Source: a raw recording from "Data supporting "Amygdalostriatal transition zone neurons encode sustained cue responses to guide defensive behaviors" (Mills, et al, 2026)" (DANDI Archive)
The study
The amygdalostriatal transition zone (ASt) lies between the amygdala and the tail of the striatum. The authors imaged Drd1a- or Drd2-expressing ASt neurons in freely moving mice during a task with a reward tone and a shock tone, or during contextual fear conditioning. In control mice, tones and outcomes were unpaired.

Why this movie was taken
It is one recording of many, not chosen for what it shows: imaged trial 17 of 30 from a male Drd2-Cre control mouse (J915), with the control counterpart of the shock tone. A head-mounted one-photon Miniscope filmed a calcium indicator (not named) that brightens when a neuron is active. Left: fluorescence, mostly out-of-focus glow. Right: local change from each pixel's baseline (30th percentile of this clip), smoothed, with diffuse background subtracted; active cells are bright spots, and paired light and dark edges are residual motion. The clip runs 0 to 28.07 s in 140 frames (about 0.2 s each, 3 raw frames averaged). The tone starts at 8.7 s (nominal length 10 s). Shock or reward deliveries are not logged. Authors' motion-corrected movie, cropped and enlarged; contrast is fixed, scale is not recorded, and the view may be rotated or mirrored.

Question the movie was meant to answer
Does activity of Drd2 ASt neurons change around a tone that predicts neither reward nor shock, and if so in which cells, when and for how long?

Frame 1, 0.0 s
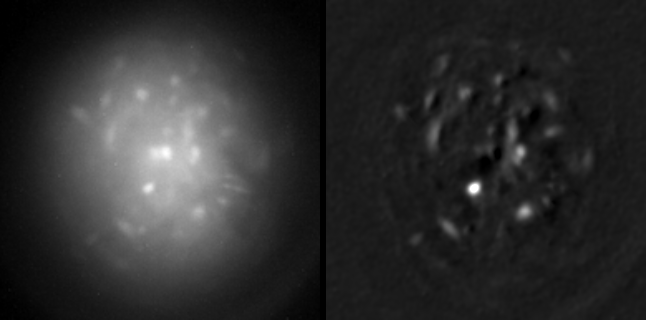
The Drd2-expressing neurons of the ASt are probably mostly striatal-type spiny projection neurons: GABAergic cells that, in other striatal regions, rest hyperpolarised and fire sparsely until enough excitatory input converges on them. From other work, auditory thalamus and cortex and the amygdala supply such input to this area, while dopamine acting on inhibitory D2 receptors tends to lower these cells' excitability. Spiking lets calcium into the soma, so the indicator reports bursts of firing, though it outlasts the spikes themselves. The tone, due in 8.7 s, has no learned pairing with shock or reward in this mouse, so it tests what sound alone, or ongoing behaviour, does to these cells.

Before the tone, activity is already present but sparse and uneven. One neuron below the centre of the field stands far above its baseline, and two others, to its side, are moderately raised. The brightest pair of cells in raw fluorescence is not elevated in the change map and borders dark patches, so their brightness probably reflects indicator level or steady calcium rather than a current event. Many fainter, elongated patches have dark flanks and may be tissue displacement. A single frame cannot show whether the active cell is rising or decaying.

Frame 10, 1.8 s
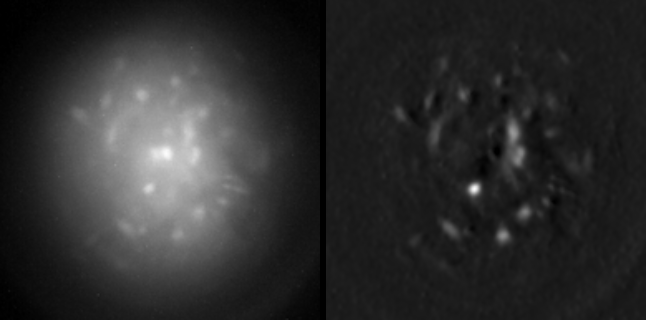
One Drd2 neuron near the lower edge of the active group fires a new burst about seven seconds before the tone, so these cells can be recruited without it. Its soma is near baseline to 0.8 s, jumps to its peak at 1.0-1.2 s and has lost about two-fifths of that gain by 1.8 s; it also appears in raw fluorescence with no matching dark edge, which argues against motion. The quick rise and slower fall fit calcium entering during a short volley of spikes, then being buffered and pumped out. Convergent excitatory input probably drove it, perhaps tied to movement: overhead tracking has the mouse moving during these seconds, though that alone does not link the two.

The strongly active neuron now proves to be decaying, as does the moderately raised cell to its side: both dim gradually, so their main bursts probably preceded the clip. Their declines are not synchronised with the new burst, suggesting separately driven cells. An elongated patch right of centre strengthens slowly, possibly from overlapping cells or neuropil, though displacement remains possible.

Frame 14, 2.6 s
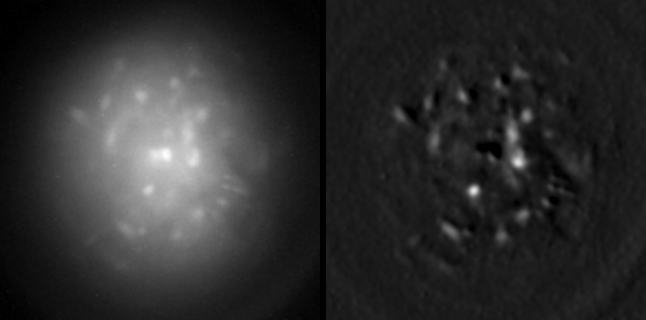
A second Drd2 neuron is now recruited, still about six seconds before the tone. At the lower end of the elongated patch right of centre, a compact soma brightens from about 2.0 s, stands out by 2.2-2.4 s and then holds. It is also brighter in raw fluorescence, so a spike burst is more likely than movement alone. The upper part of the patch does not rise with it, so the patch probably contains at least two separately driven sources. A small cell above it starts to rise at 2.4-2.6 s, but one or two frames cannot yet establish a burst.

Meanwhile the lower-edge neuron falls to about a third of its peak, and the strongly active neuron dims only slightly, consistent with calcium clearance after spiking. Activity is therefore passing between individual cells rather than rising across the population.

The central bright pair falls further below its baseline. Reduced firing is possible, but dark flanks deepening beside many cells at once suggest that tissue displacement contributes.

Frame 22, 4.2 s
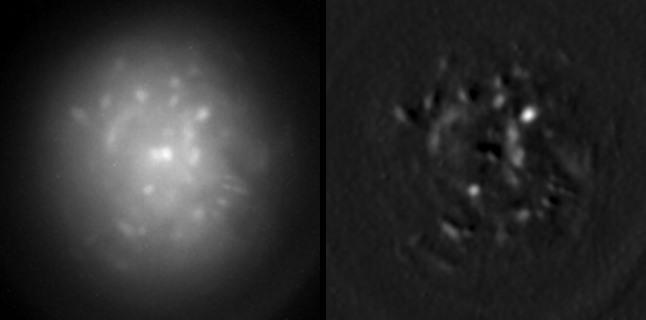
The small Drd2 neuron above the elongated patch, uncertain at 2.6 s, has now fired a clear burst, the largest rise so far, still more than four seconds before the tone. Its soma brightens steeply from 2.6 s to a peak at 3.2 s, then begins to fall at once and has lost about a third of its gain by 4.2 s. The raw fluorescence brightens too, so this is not displacement. A climb lasting about 0.6 s suggests calcium from repeated spikes adding up faster than the cell could clear it.

The neuron at the patch's lower end dims as this one climbs. That handover need not mean inhibition: spiny neurons inhibit one another through collaterals in other striatal regions, but separate excitatory inputs would look the same. Another small soma, up and to the side of the active cell, climbs from about 3.8 s in both views, the start of a further burst.

The first strongly active neuron keeps decaying. The central pair stays below baseline without tracking these bursts, so its cause remains unresolved.

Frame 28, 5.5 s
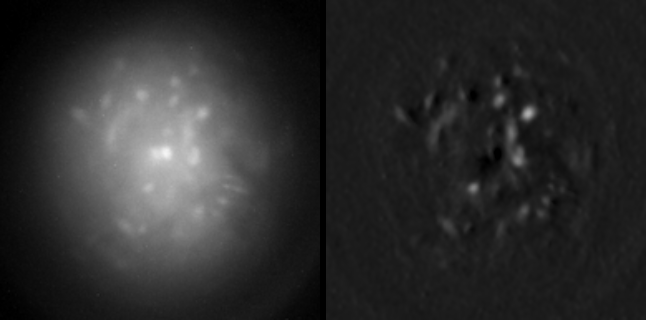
Another Drd2 neuron completes a clear burst while most others clear calcium, about four seconds before the tone. The small soma that appeared near 4.0 s climbs to a peak at about 4.6 s, a gain roughly four-fifths of the lower-edge neuron's at 1.0 s, and has lost about a third of it by 5.5 s. The soma at the lower end of the elongated patch steps up again at 4.6-4.8 s, by about a third of its first rise, probably from a few more spikes. The mouse is moving again in these seconds, so movement-related input could have reached both cells, though one coincidence cannot show it.

The neuron that fired the largest burst dims smoothly but is still the brightest cell at 5.5 s. Its fall is much slower than its rise, as expected when buffering, extrusion and indicator unbinding outlast spiking, though a few late spikes could also slow it. The first strongly active neuron fades in parallel.

One side of the dark central area recovers as light-dark edges near the lower margin fade together. This strengthens displacement over reduced firing as the cause of much of that darkening, although one dark spot persists.

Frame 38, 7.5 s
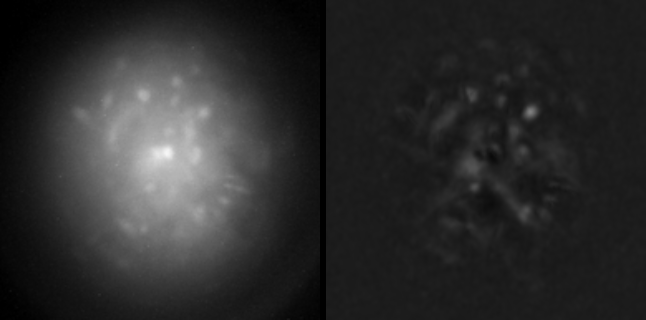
From 5.5 to 7.1 s the Drd2 neurons mainly clear calcium, and no clear new burst begins. The neuron that fired the largest burst dims slowly, as does the first strongly active neuron, while the soma at the lower end of the elongated patch fades further.

Between 7.1 and 7.5 s an out-of-focus neuron beside the central pair probably starts to fire. A rounded glow appears there from about 7.3 s with straight processes spreading from it, none with a matching dark edge, so a blurred soma and its dendrites filling with calcium fit better than vessels. A focus change alone could brighten the area but would not readily draw processes converging on one body.

The field also slides slightly in one direction, and many faint patches and their dark flanks weaken together, faster than the preceding calcium decay. Overhead tracking records no body movement from 7.0 s, so locomotion did not cause the slide; a head movement or an alignment error could have. The largest-burst neuron stays bright through it, supporting a real calcium signal.

The central pair's earlier darkening now looks mostly like displacement, since much of it disappears abruptly; much of the elongated patch probably was too. All this precedes the tone by over a second, so sound did not cause it.

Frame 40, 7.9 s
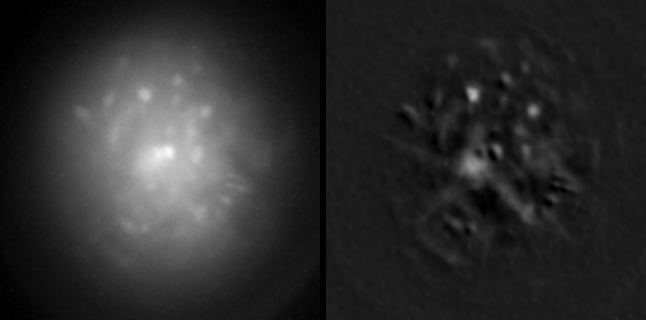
One Drd2 neuron in the upper field probably fires a burst about a second before the tone, together with the out-of-focus neuron beside the central pair. The upper cell's compact soma climbs from faint at 7.5 s to the brightest cell at 7.9 s and also brightens in raw fluorescence. Its gain exceeds that of most moving edges, though displacement may add to it; a slow decay after the field settles would confirm calcium entry. The glow beside the pair strengthens in step, and several straight processes now converge on it, as dendrites meet a soma lying above or below the focal plane. The two rises begin within about 0.2 s of each other, so a shared input is possible.

Paired light and dark edges sharpen together across the field, including around the central pair, so they are not separate bursts. The first strongly active neuron vanishes much faster than it had been decaying, which displacement or nearby glow subtraction explains better than sudden calcium clearance. The largest-burst neuron dims but stays distinct.

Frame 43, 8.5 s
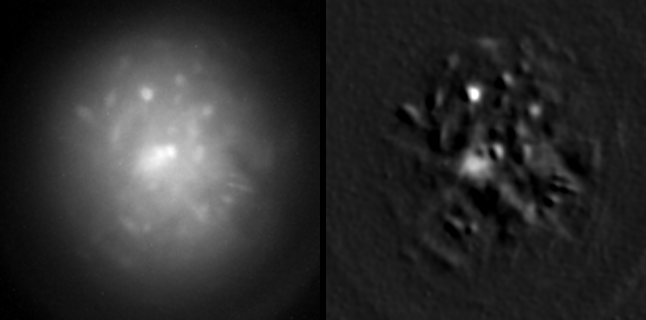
The upper Drd2 neuron probably keeps firing while the field is displaced, and all of this still precedes the tone. Its soma brightens through 8.3 s and gains little more by 8.5 s. That makes about a second of climbing, longer than a single spike would give and more like calcium adding up over repeated spikes. A dark edge now grows on one side, so displacement of this already bright cell inflates the change. Its gain still far exceeds that edge, unlike the central pair, where light and dark halves nearly balance. The decay remains the test.

The out-of-focus neuron beside the pair climbs over the same second and nearly levels off by 8.3-8.5 s, its radiating dendrites still bright, which fits a parallel train of spikes. Its light blurs one of the pair.

Somata across the field gain dark edges on the same side, as expected if the image has slid further one way. The tracked body is still, so this may be a head movement, or the bright neuron itself may have biased the alignment of the recording. The largest-burst neuron keeps dimming slowly, consistent with calcium clearance. Sound will therefore reach a network that is already active, so the tone's onset lacks a quiet baseline.

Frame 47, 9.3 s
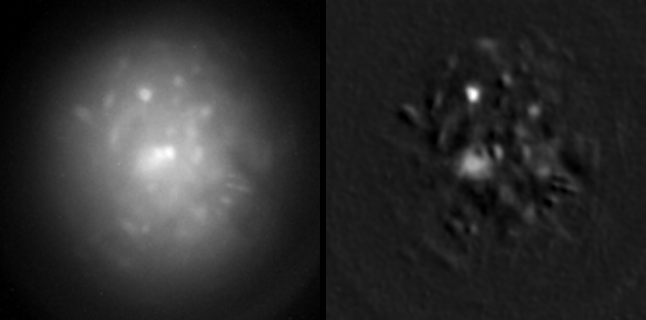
The Drd2 neurons show no population-wide surge in the first 0.6 s of the tone. Only one faint, compact spot emerges, right of centre just above the dark-edged streaks. It steps up between 8.7 and 8.9 s, in the first frames of sound, while the light-dark edges around it are already weakening, and holds to 9.3 s. It could be a weak burst reached by auditory input, but its gain is a quarter or less of the clear bursts before the tone and the field is still shifting, so one trial cannot tie it to sound.

Light and dark edges fade across the field, so it is partly sliding back. The upper neuron stays near its maximum as its dark edge shrinks, which supports a real calcium rise. Its plateau began before the tone and fits continued spiking or slow clearance. The largest-burst neuron keeps dimming, with no sign of renewed firing.

The glow beside the central pair dims by only about a fifth while its radiating processes fade strongly, as expected of an out-of-focus neuron whose thin dendrites clear calcium before its soma.

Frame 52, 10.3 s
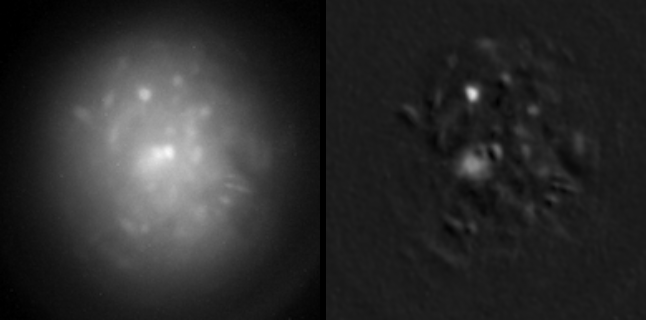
The Drd2 neurons still give no population-wide response from 0.6 to 1.6 s into the tone, and most already active sources are fading. The one candidate tone response, the faint spot above the streaks, dims steadily and is almost lost by 10.3 s. It loses light faster than the field slides back, so a brief, weak burst fits better than displacement, but its small size and single occurrence leave any link to the sound open.

The upper neuron dims only slightly while its surroundings flatten. This further supports a real calcium rise, with slow clearance or a few continuing spikes holding it up. The largest-burst neuron keeps fading without renewed firing.

The rounded glow beside the central pair declines gradually, to about two-thirds of its peak, as calcium in an out-of-focus soma would. The pair's own light-dark edges persist, so the field has not fully returned. A faint elongated patch strengthening at the far right borders a dark streak, making a vessel or tissue shift likelier than a new burst.

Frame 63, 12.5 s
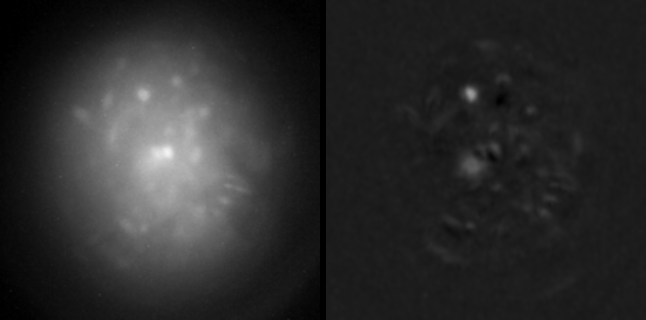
The Drd2 neurons are mainly clearing calcium from 1.6 to 3.8 s into the tone. No soma begins a clear burst, so continuing sound does not visibly recruit these cells on this trial, although isolated spikes could go undetected.

The upper neuron now gives the decay that was missing: it dims smoothly to about half its peak but remains the brightest source at 12.5 s. That slow fall after a pre-tone rise fits spike-driven calcium being buffered and extruded, perhaps prolonged by a few late spikes. The largest-burst neuron fades almost to baseline. The rounded glow beside the central pair still holds about two-fifths of its peak although the field has slid almost fully back, so an out-of-focus neuron clearing calcium explains it better than defocus.

A dark patch beside the upper neuron deepens while most edges fade. It lies on the small soma that fired at about 4.6 s, whose raw fluorescence only keeps declining smoothly, with no step at the tone. That cell has probably returned to rest, below a reference level raised by its own activity, and glow subtraction around the bright neighbour may deepen the dark; it is not evidence of inhibition by sound.

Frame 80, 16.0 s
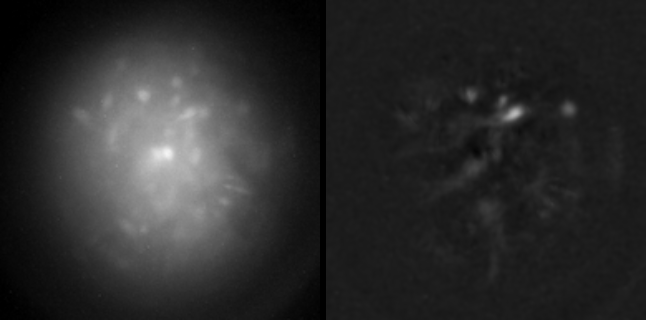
Three Drd2 neurons probably fire in turn 4 to 7 s into the tone. Their staggered timing argues against a shared response to its onset, and the tracked mouse is motionless throughout, so locomotion did not drive them; later sound, small head movements or an unlogged outcome could contribute. A soma at the edge of the field is bright by 13.1 s, with branching processes converging on it and no matching dark edges, so calcium probably rose in its dendrites too. The processes nearly vanish by 14.7 s while the soma dims slowly, as expected where membrane is large relative to volume. Such conspicuous processes could belong to a cholinergic interneuron, a striatal type that expresses D2 receptors (PMC13201114).

The small soma that fired at about 4.6 s, dark at 12.5 s, fires again: it starts to rise at 14.7 s and peaks near 15.5 s. One cell can thus be recruited before and during the tone. At 16.0 s an elongated soma flares nearby with a fan of long processes. A blurred body with a descending process brightens below the central pair at the same moment, probably another out-of-focus neuron.

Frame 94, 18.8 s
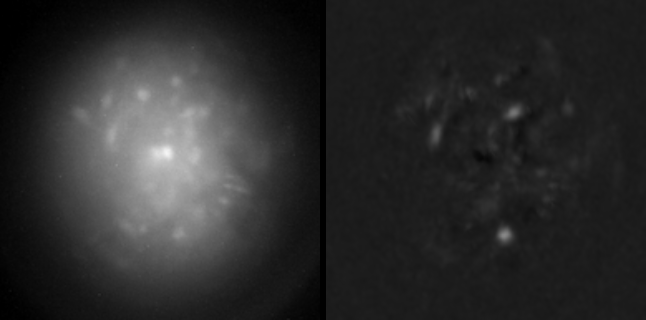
Drd2 neurons keep being recruited one at a time late in the tone, with no population-wide change. The elongated soma holds near its peak to 16.4 s, then dims slowly, while its process is almost lost by 17.4 s; thin processes, with more membrane per volume, should clear calcium faster.

Below the central pair, a blurred source with a descending process fades by 17.4 s, returns at 17.8 s beside a second diffuse spot, and is weak again by 18.4 s. The recurring shape suggests an out-of-focus neuron and its dendrite, although such brief flashes could include focus changes.

The lower-edge neuron that fired at 1.0 s fires again: its soma brightens from 18.2 s, peaks near 18.6 s in both views and is still bright at 18.8 s. An elongated soma across the field also rises from about 18.2 to 18.8 s, with a faint process. Both rises begin before the nominal tone end at 18.7 s, so offset did not trigger them. Their near-coincidence could reflect shared input or chance.

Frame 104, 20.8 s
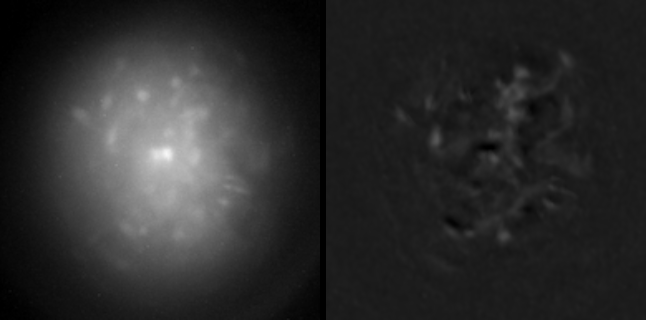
The Drd2 neurons show no population-wide burst in the two seconds after the tone's nominal end, but the lower-edge neuron fires once more. Its soma dims to 19.4 s, jumps back to its 18.6 s level at 19.6 s, and then loses more than half of that by 20.8 s. This fall is as fast as its own decay after the 1.0 s burst, so calcium clearance accounts for it without defocus. The elongated soma above the central pair keeps dimming, and the one across the field barely fades.

A small soma near the upper margin emerges at 19.8 s, strengthens to 20.4 s and holds. It is also clearer in raw fluorescence, so a modest burst is probable.

A branching network spreads across the field and strengthens sharply at 20.4-20.8 s. The field shifts much less than before the tone, and most branches brighten without a dark partner, one of them curving out to a small soma. Dendrites of neurons starting to fire, some out of focus, are therefore likelier than vessels moving through focus, although no bright parent soma yet accounts for most of it and the pair's dark edge shows that a small shift contributes.

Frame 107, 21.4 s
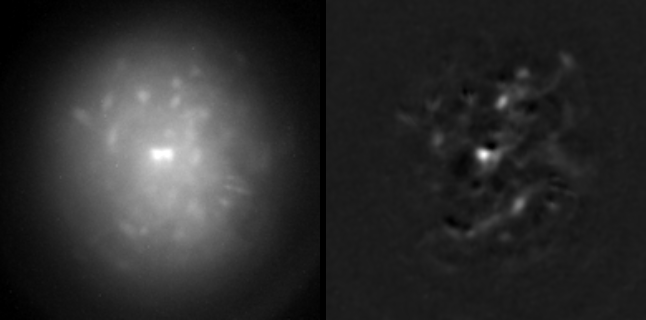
Three separated Drd2 neurons probably fire almost together, about 2.3 s after the tone's nominal end, the closest synchrony so far. One member of the central pair, a soma in the upper field and another in the lower field all begin brightening at 20.8-21.0 s. The upper soma is the small cell that fired near 4.6 and 15.5 s, so this is its third burst. The first two are still climbing at 21.4 s, while the lower one nearly levels off after 21.2 s. The central cell and the upper soma also brighten clearly in raw fluorescence. The central cell's gain outgrows its shrinking dark edge, so calcium entry probably adds to displacement there. Shared excitatory input, perhaps from an unlogged outcome, could recruit all three; overhead tracking shows the mouse still, so locomotion did not. The field is still shifting slightly, and slow decays would favour spiking.

The lower soma sits on the branching band seen at 20.8 s, so part of that band may be its dendrites. Elsewhere the network weakens, and the lower-margin soma keeps fading, so this is not a population-wide surge.

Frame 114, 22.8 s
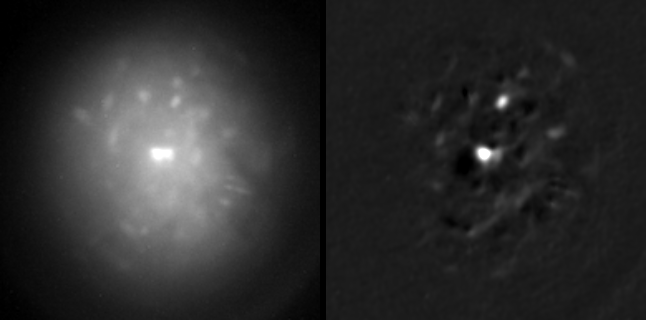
Two Drd2 neurons, one member of the central pair and the soma in the upper field, probably keep firing 3 to 4 s after the tone's nominal end. The upper soma climbs until about 22.6 s, more than a second and a half after it began. The central cell reaches the display limit by about 22 s, so the end of its rise is hidden. Such long rises suggest calcium adding up over repeated spikes. Both also brighten in raw fluorescence while the faint network around them weakens, so displacement no longer explains most of their gain. Their parallel climbs fit shared input, but one coincidence cannot establish it.

The lower soma stops earlier: it fades from 21.6 s and has lost about half its gain by 22.4 s, much as the lower-edge neuron did after 1.0 s. It probably fired a shorter burst, so the three cells started together but did not keep firing together.

Another soma, to the right of the pair, emerges at 22.2-22.4 s and strengthens to 22.8 s in both views, probably a separate, later burst. The dark area beside the central cell deepens as that cell brightens; surround subtraction or residual displacement could cause this, so it is not evidence of inhibition.

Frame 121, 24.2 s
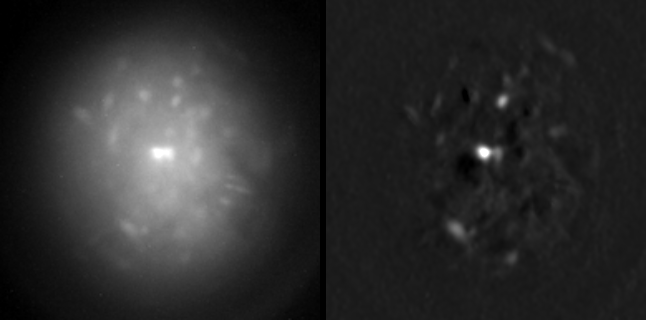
The upper Drd2 neuron now clears calcium slowly, dimming smoothly from 22.8 to 24.2 s. This is the decay I was waiting for, and it supports spiking over a passing focus change. Its central partner stays very bright, shrinking only slightly. It may still be firing, though display saturation could hide an early decline, so their parallel climbs do not show that the two stopped together. The soma to the right of the pair fades without strengthening further, so its burst was weak and brief.

A different neuron, in the lower field, probably begins a burst about 5 s after the tone's nominal end. Its elongated soma replaces a dark patch by 23.8 s, then strengthens to 24.2 s and also brightens in raw fluorescence. The nearby band fades as the tissue settles, so refocusing may contribute to the first step, but less readily to the continued climb. A smaller spot toward the lower margin rises alongside it, too faint to call a burst. Recruitment therefore remains sparse.

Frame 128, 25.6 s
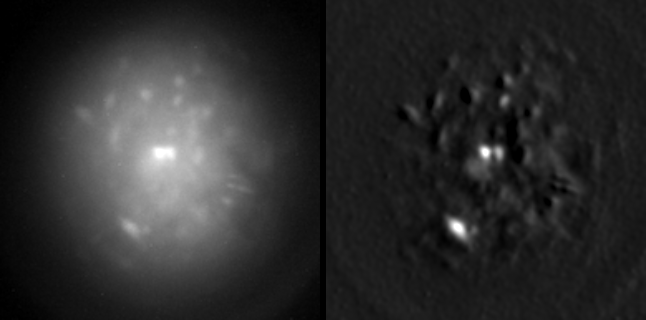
The elongated Drd2 neuron in the lower field keeps firing about 5.5 to 7 s after the tone's nominal end. Its soma climbs steadily and is still gaining in raw fluorescence at 25.6 s, although the change map reaches its display limit from about 25.4 s and seems to level off. The rise precedes the new shift of the field and already spans about two seconds, so calcium adding up over repeated spikes explains it better than refocusing. A short extension at one end may be a proximal dendrite. The fainter spot toward the lower margin is lost by 25.2 s, so it was at most a weak event.

The upper soma keeps clearing calcium slowly, and its central partner now dims slightly as well, so firing has probably eased in both.

From 25.4 s, light-dark edges sharpen across the field. Overhead tracking shows the body still, so a head movement or an alignment error is likelier than locomotion. The other central cell brightens with them, so displacement may explain its gain. The dark area beside the pair becomes a rounded glow at the same place as at 7.5 s, so the same out-of-focus neuron is probably firing again, though the shift may add to it.

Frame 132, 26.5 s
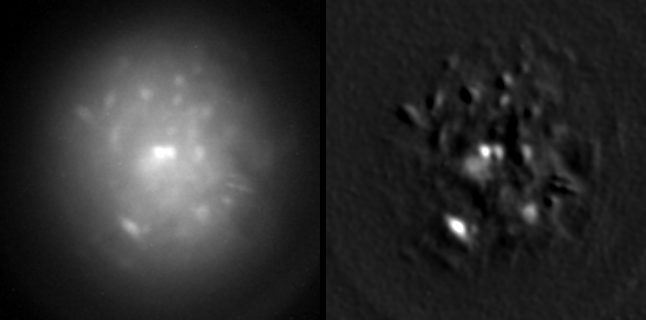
A Drd2 neuron in the lower field, across from the elongated soma, probably begins a burst about 7 to 8 s after the tone's nominal end. Its compact soma, which was already decaying at the start of the clip, emerges from a faint patch at 25.8 s, climbs through 26.5 s and brightens in raw fluorescence too. Light-dark edges elsewhere change little after 26.1 s, so calcium entry explains the continued climb better than displacement. A soma to the right of the central pair, also raised at the start of the clip, brightens in both views by 26.5 s, but the dark patch beside it shrinks, so the field sliding back may contribute.

The elongated neuron reaches its peak near 26.1 s and has barely faded by 26.5 s, consistent with slow clearance or a few continuing spikes. The central pair holds with its displaced edges, so it shows no clear new burst.

The rounded glow peaks near 26.1-26.3 s at the same place as before the tone, as the out-of-focus neuron firing again would, though the accompanying shift may exaggerate it. Recruitment is still sparse and long after the sound, so this looks like ongoing activity.

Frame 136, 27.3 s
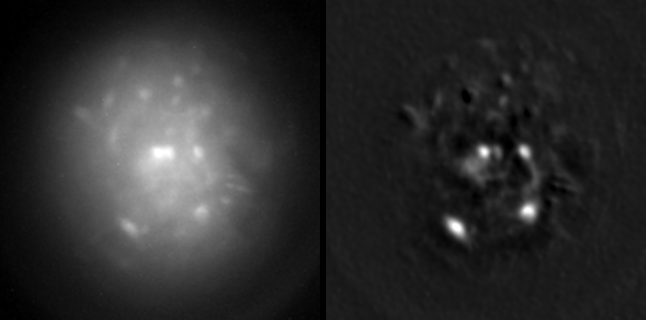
Two Drd2 neurons, the compact soma in the lower field and the soma to the right of the central pair, probably keep firing together about 8 to 8.6 s after the tone's nominal end. Both climb through 27.3 s and brighten in raw fluorescence while light-dark edges weaken elsewhere. Sustained calcium entry therefore now explains the right-hand soma better than the tissue movement I considered at 26.5 s. Their parallel rises could reflect shared input or chance; overhead tracking shows no body movement.

A curved process between them strengthens from about 26.9 s. It appears continuous with the right-hand soma, so it is probably that cell's dendrite filling with calcium, though it could belong to the lower cell or be a vessel edge.

The elongated neuron dims only slightly, consistent with slow clearance. The second central cell fades with its displaced edges, supporting displacement as the cause of its earlier gain. The rounded glow has lost only about a quarter of its peak while the field has slid about halfway back, so it does not simply follow the shift, which supports calcium in an out-of-focus neuron.

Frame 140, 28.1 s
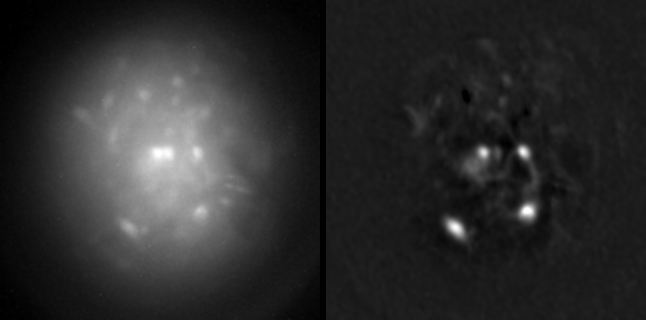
The two late-firing Drd2 neurons stop gaining calcium and stay near their peaks until the clip ends, about 9.4 s after the tone's nominal end. Neither the compact lower soma nor the soma to the right of the central pair shows a clear decay, so clearance may just balance a few continuing spikes. The curved process persists while light-dark edges fade, and two fainter lines also meet the right-hand soma, one arching toward the central glow and one running up from it. Convergence on an active soma favours dendrites over a vessel, though overlapping fibres remain possible.

The elongated neuron dims slowly, and the central pair and the glow weaken slightly as the field settles.

Across this trial, Drd2 neurons fired sparsely before, during and after the tone, mostly one to three at a time, and several cells fired more than once. No population response followed its onset, but one trial with a shifting field cannot exclude weak sound-evoked activity.

